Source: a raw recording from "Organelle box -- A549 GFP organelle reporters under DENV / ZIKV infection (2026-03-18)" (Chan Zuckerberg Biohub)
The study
Live A549 human lung adenocarcinoma cells, each well carrying one GFP-tagged organelle marker, were imaged in 3D every 6 h on a spinning-disk confocal, either uninfected (two replicate wells) or infected with Dengue or Zika virus. The collection pairs organelle reporters with label-free phase over time.

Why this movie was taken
It is one field of uninfected control well A1, one of 18 uninfected fields with this marker; it was not chosen for what it shows and may be uneventful. Left panel: GFP-tagged MAP4, a marker for microtubules, as a maximum projection that may not span the cells' whole depth (gamma 0.7; the brightest parts can saturate). Right panel: label-free phase of the same field, one plane, reconstructed from brightfield. Scale 0.353 µm per pixel. There are only 4 frames, at 0, 6, 12 and 18 h after the first, so cells can move, divide or detach unseen between them. No virus was added to this well. Display contrast is fixed across the movies with this marker; bleaching, drift and focus are not corrected. Fields of one well may overlap and are not independent replicates.

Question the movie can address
How do the MAP4 signal and the number, shape and arrangement of uninfected cells compare across the four time points?

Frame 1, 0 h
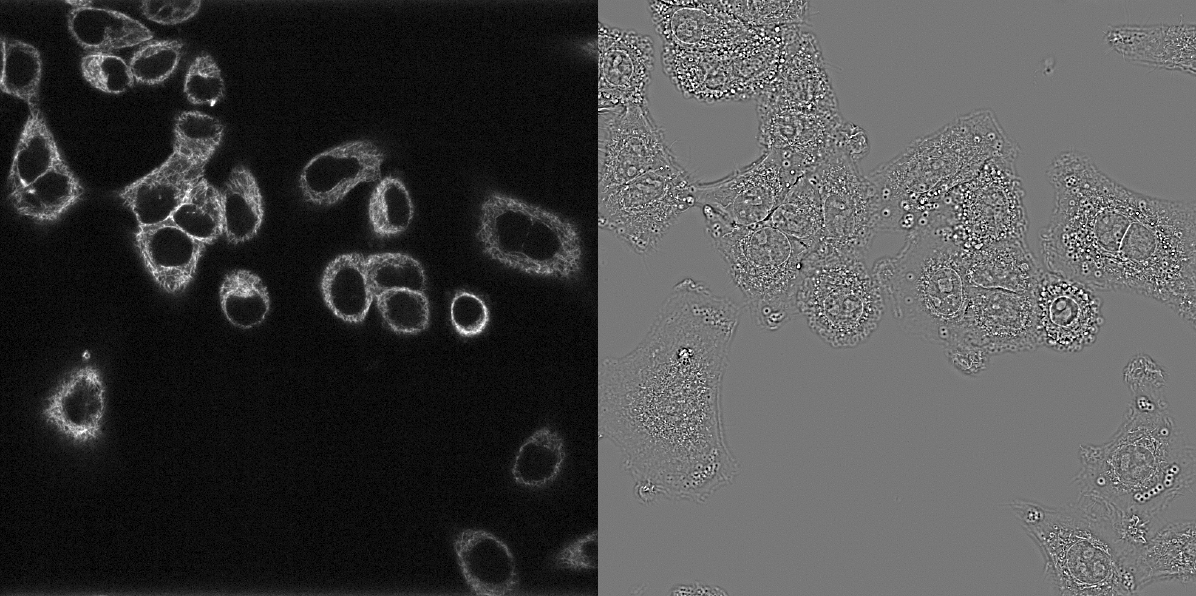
These A549 cells are lung adenocarcinoma cells that grow as adherent epithelial islands, and their interphase microtubules position organelles, carry vesicles and support cell shape. MAP4 binds along the microtubule lattice and stabilises it. In other work, mitotic kinases phosphorylate MAP4 and loosen its binding as the array is rebuilt into a spindle (PMC7479186). This uninfected well sets the baseline for infected ones: how microtubules, cell number and cell shape vary through ordinary growth and movement over 18 h.

The population is almost entirely in interphase and covers about half the substrate. Some 27 cells carry MAP4 on fine, interwoven filaments around 28 dark nuclei, and no spindle is visible. The MAP4 networks look like separate clusters, but phase shows that thin cytoplasm already joins most of these cells into one loose, branching island; a few cells at lower right and upper right stand apart, and a broad cell at lower left is almost separate. The projection probably misses that thin periphery, so the networks should not be read as collapsed around the nucleus.

At the left, two adjoining cells hold short, bright MAP4 bars facing each other across their shared border, probably the microtubule bundles of a late cytokinetic bridge between new sisters. At the right, one wide network surrounds two abutting nuclei that phase separates by a sharp line, so that cell may be binucleate. One compact, rounded cell has a bright MAP4 rim around a still-distinct nucleus; it may be poorly spread, entering mitosis or stressed, and one frame cannot decide.

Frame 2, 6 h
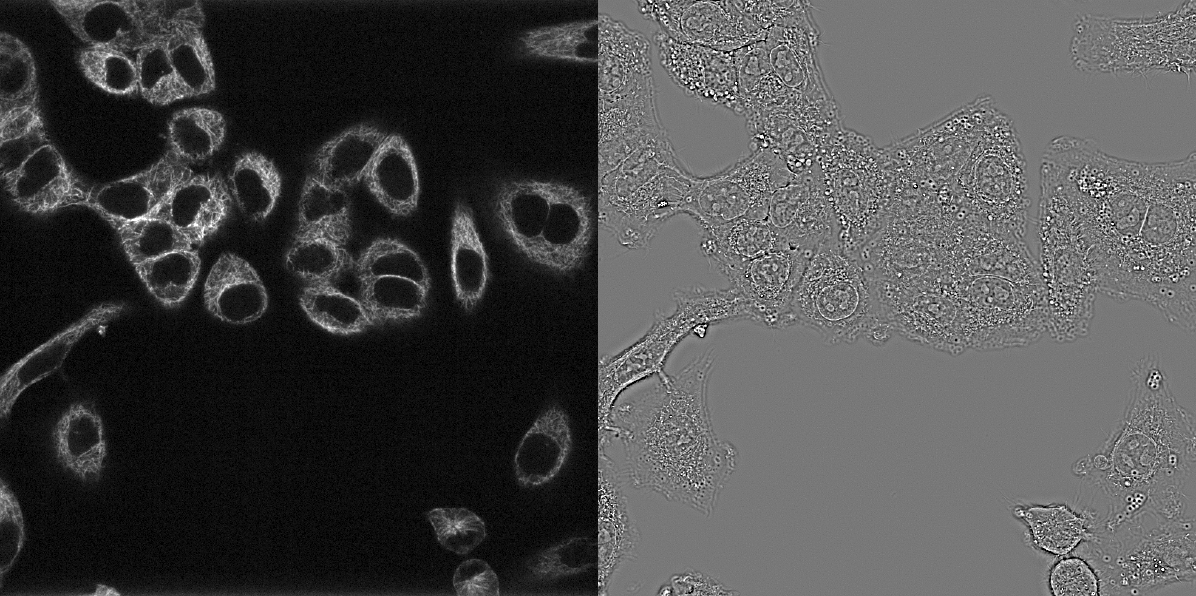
The population is growing, from about 28 nuclei to about 34, through division, entry from outside and perhaps plane changes. Near the lower right, two small, rounded cells touch where one interphase cell lay at 0 h. They are probably its new daughters: their nuclei face each other across the contact, while MAP4 filaments fan out from the far side of each, where the separated spindle poles would have left the centrosomes. The interphase array is being rebuilt there, although the spindle itself fell between frames.

The central cluster has gone from five nuclei to seven. The two extra cells lie on its left flank with sparser MAP4 networks, so one or two divisions there are likely, though neighbours could have slid in. The compact cell is gone from its place, and an elongated cell with lengthwise filaments stands nearby. If it is the same cell, it spread and polarised, though division or departure remains possible. The left pair has lost its bright bars, consistent with a finished cytokinetic bridge, and MAP4 filaments now span the narrow bridge of cytoplasm that already linked it to the neighbouring cells.

A long cell has moved in at the left with filaments along its axis, probably supporting polarised migration. The broad cell beneath it has drawn in its margins. At the right, the two abutting nuclei still share one network, leaving a binucleate cell or close sisters possible.

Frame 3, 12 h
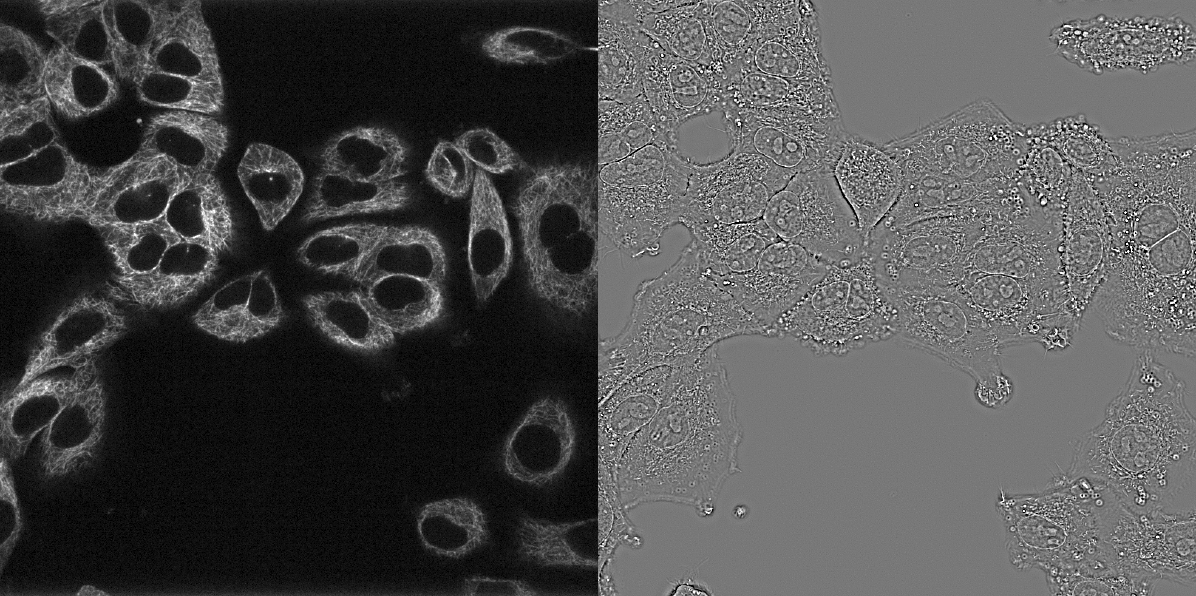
The cell sheet is growing mainly by adding cells: phase shows them covering about 65% of the substrate, against 56% at 6 h, while the area per nucleus stays near 750 µm². About 37 nuclei are visible. In the left island, broader MAP4 networks fill the cytoplasm between nuclei, and cells now encircle a patch of bare substrate about 20 µm wide. The long cell at lower left no longer stands apart; three cells with interphase networks cluster there, though their ancestry is uncertain.

One probable daughter at lower right has flattened and rebuilt a full network around its nucleus, while the other cannot be followed securely. Two small adjoining cells have appeared above the spindle-shaped cell just as the nearest cell of the central group vanished from its place; they are probably its daughters, displaced about 20 µm. One central cell has drawn its margins into a compact teardrop. Its filaments fan from a bright band along the nuclear edge, and a single MAP4 spot lies over the nucleus, perhaps a centrosome; it may be preparing to divide, but it still holds an interphase array.

Below it, a cell with one rounded nucleus at 6 h now has two nuclei, each with its own outline and nucleoli in phase, separated by a thin MAP4 strand while one network continues beneath both. A mitosis with failed cytokinesis is the likeliest cause; tightly pressed sisters or a deeply lobed nucleus are less likely. The right-hand pair persists, so binucleation remains possible.

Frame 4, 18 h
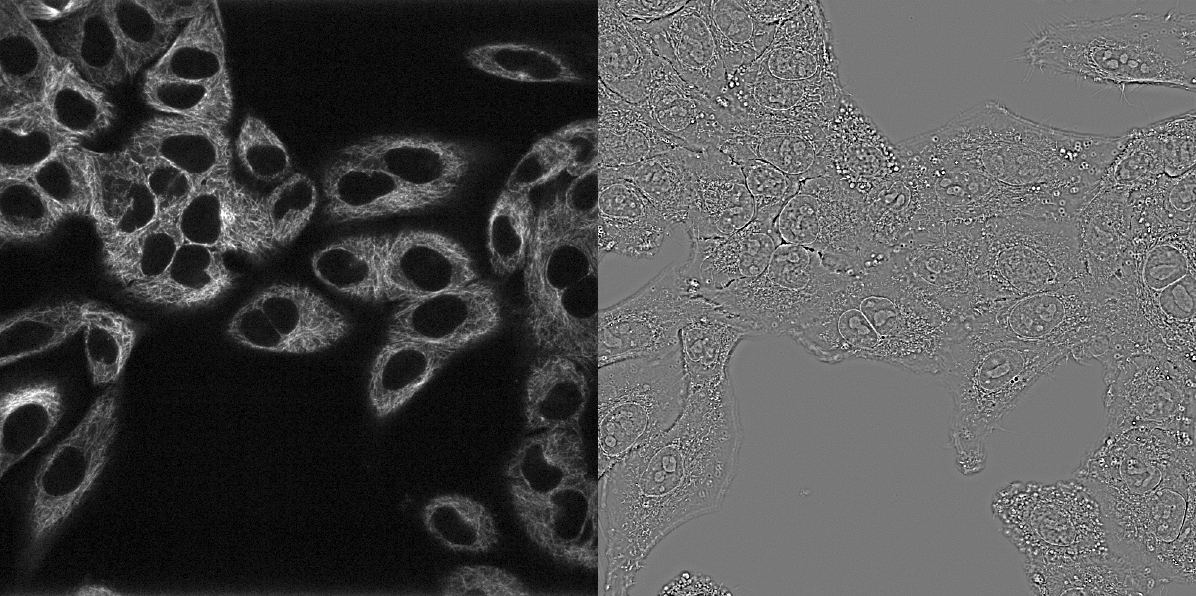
The sheet keeps filling in, with 42 to 44 nuclei visible compared with about 28 at 0 h and cells covering about 72% of the substrate, up from 50%. The area per nucleus has stayed at roughly 700 to 800 µm², so added cells, more than flatter ones, account for the growth. The left island's bare patch is closed in phase, although MAP4 stays sparse there, so thin cytoplasm probably sealed it. That island also holds an extra small nucleus wedged among its neighbours. The compact central cell has given way to two small, adjoining cells with interphase networks. They may be its daughters, but one is packed with vesicles and the other is not, so a neighbour could have moved in.

The two-nucleus cell below keeps two distinct nuclei beside one MAP4 network gathered on one side. Their persistence for another 6 h, larger and with no cell border crossing the cytoplasm, strengthens binucleation over a grooved nucleus, probably through failed cytokinesis. The right-hand pair also persists as two abutting nuclei.

The lowest central cell has stretched toward open substrate, drawing its group's MAP4 networks into a chain. At lower left the nuclei and their networks have moved apart and some lengthened, while phase shows the cells still joined by thin cytoplasm; a small cell touching its neighbour at the tip may be a new daughter. No spindle was caught, but networks remain filamentous throughout: the uninfected baseline is growth and continual reshaping without evident microtubule collapse.

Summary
These A549 cells form a growing, motile epithelial population in which interphase microtubules, marked by MAP4, support spreading, polarity and internal organisation. Each division requires that array to be dismantled and rebuilt. At 0 h about 27 cells covered half the substrate; their MAP4 networks looked clustered, but thin cytoplasm already joined most of them into one loose island. By 6 h two small, touching cells with mirror-image fans of filaments lay near one interphase cell's former position, probably daughters rebuilding their networks, the central cluster had gained two nuclei, and an elongated cell had entered at the left with filaments along its axis. By 12 h cells encircled a bare patch, one probable daughter had flattened and surrounded its nucleus with a full network, another small pair had appeared beside the central group, and one central cell had acquired two nuclei. By 18 h 42 to 44 nuclei were visible, the patch was closed in phase, and cells covered about 72% of the substrate. No spindle was caught here, although the same marker shows spindles clearly in another uninfected field, so division is inferred from probable daughter pairs and rising numbers, to which cells entering the field also contributed.

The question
The movie answers this partly. Visible nuclei rose from about 28 at 0 h to 34 at 6 h, 37 at 12 h and 42 to 44 at 18 h, but division, entry and focal changes cannot be fully separated. Cell cover rose from about 50% to 56, 65 and 72%, while the area per nucleus stayed at roughly 700 to 800 µm²: the sheet grew by gaining cells, with no clear change in average spreading. Arrangement changed by filling gaps and joining outlying cells to a mass that was already largely connected. MAP4 remained filamentous in all four frames, and its detectable network rose from roughly 30% to 45% of the cell-covered area. Its typical brightness within that area did not change. Because focus and bleaching are uncorrected, this does not establish higher MAP4 levels or microtubule mass. One field cannot represent the well.

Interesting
1. A central cell with one nucleus at 0 and 6 h had two nuclei, each with nucleoli, at 12 h, and kept both beside one MAP4 network at 18 h. This suggests failed cytokinesis; I am moderately confident, since closely pressed sisters remain possible. Imaging every few minutes with membrane and DNA markers would decide.

2. The right-hand cell probably stayed binucleate for 18 h: phase already shows a dividing line between its nuclei at 0 h. It may be arrested or simply between divisions, as 18 h is too short to tell. In other work, forced cytokinesis failure in A549 cells activated p53 and p21-dependent arrest (PMC5287111), whereas fibroblasts cycled on when blocked without damaging drugs (PMC554097). Confidence is moderate for binucleation and low for arrest. A FUCCI cell-cycle reporter, with p53 and p21 staining, would test this.

3. MAP4 networks reached farther from nuclei as time passed. Two other uninfected fields, one still made of separate islands, and two virus-exposed fields showed a similar rise, so closing of gaps in this field is unlikely to be the whole cause; time in culture, microtubules extending outward or a shared change of focal plane remain possible. Confidence in any one cause is low. Full-depth stacks with tubulin and membrane labels, compared at matched local density, would separate these explanations.

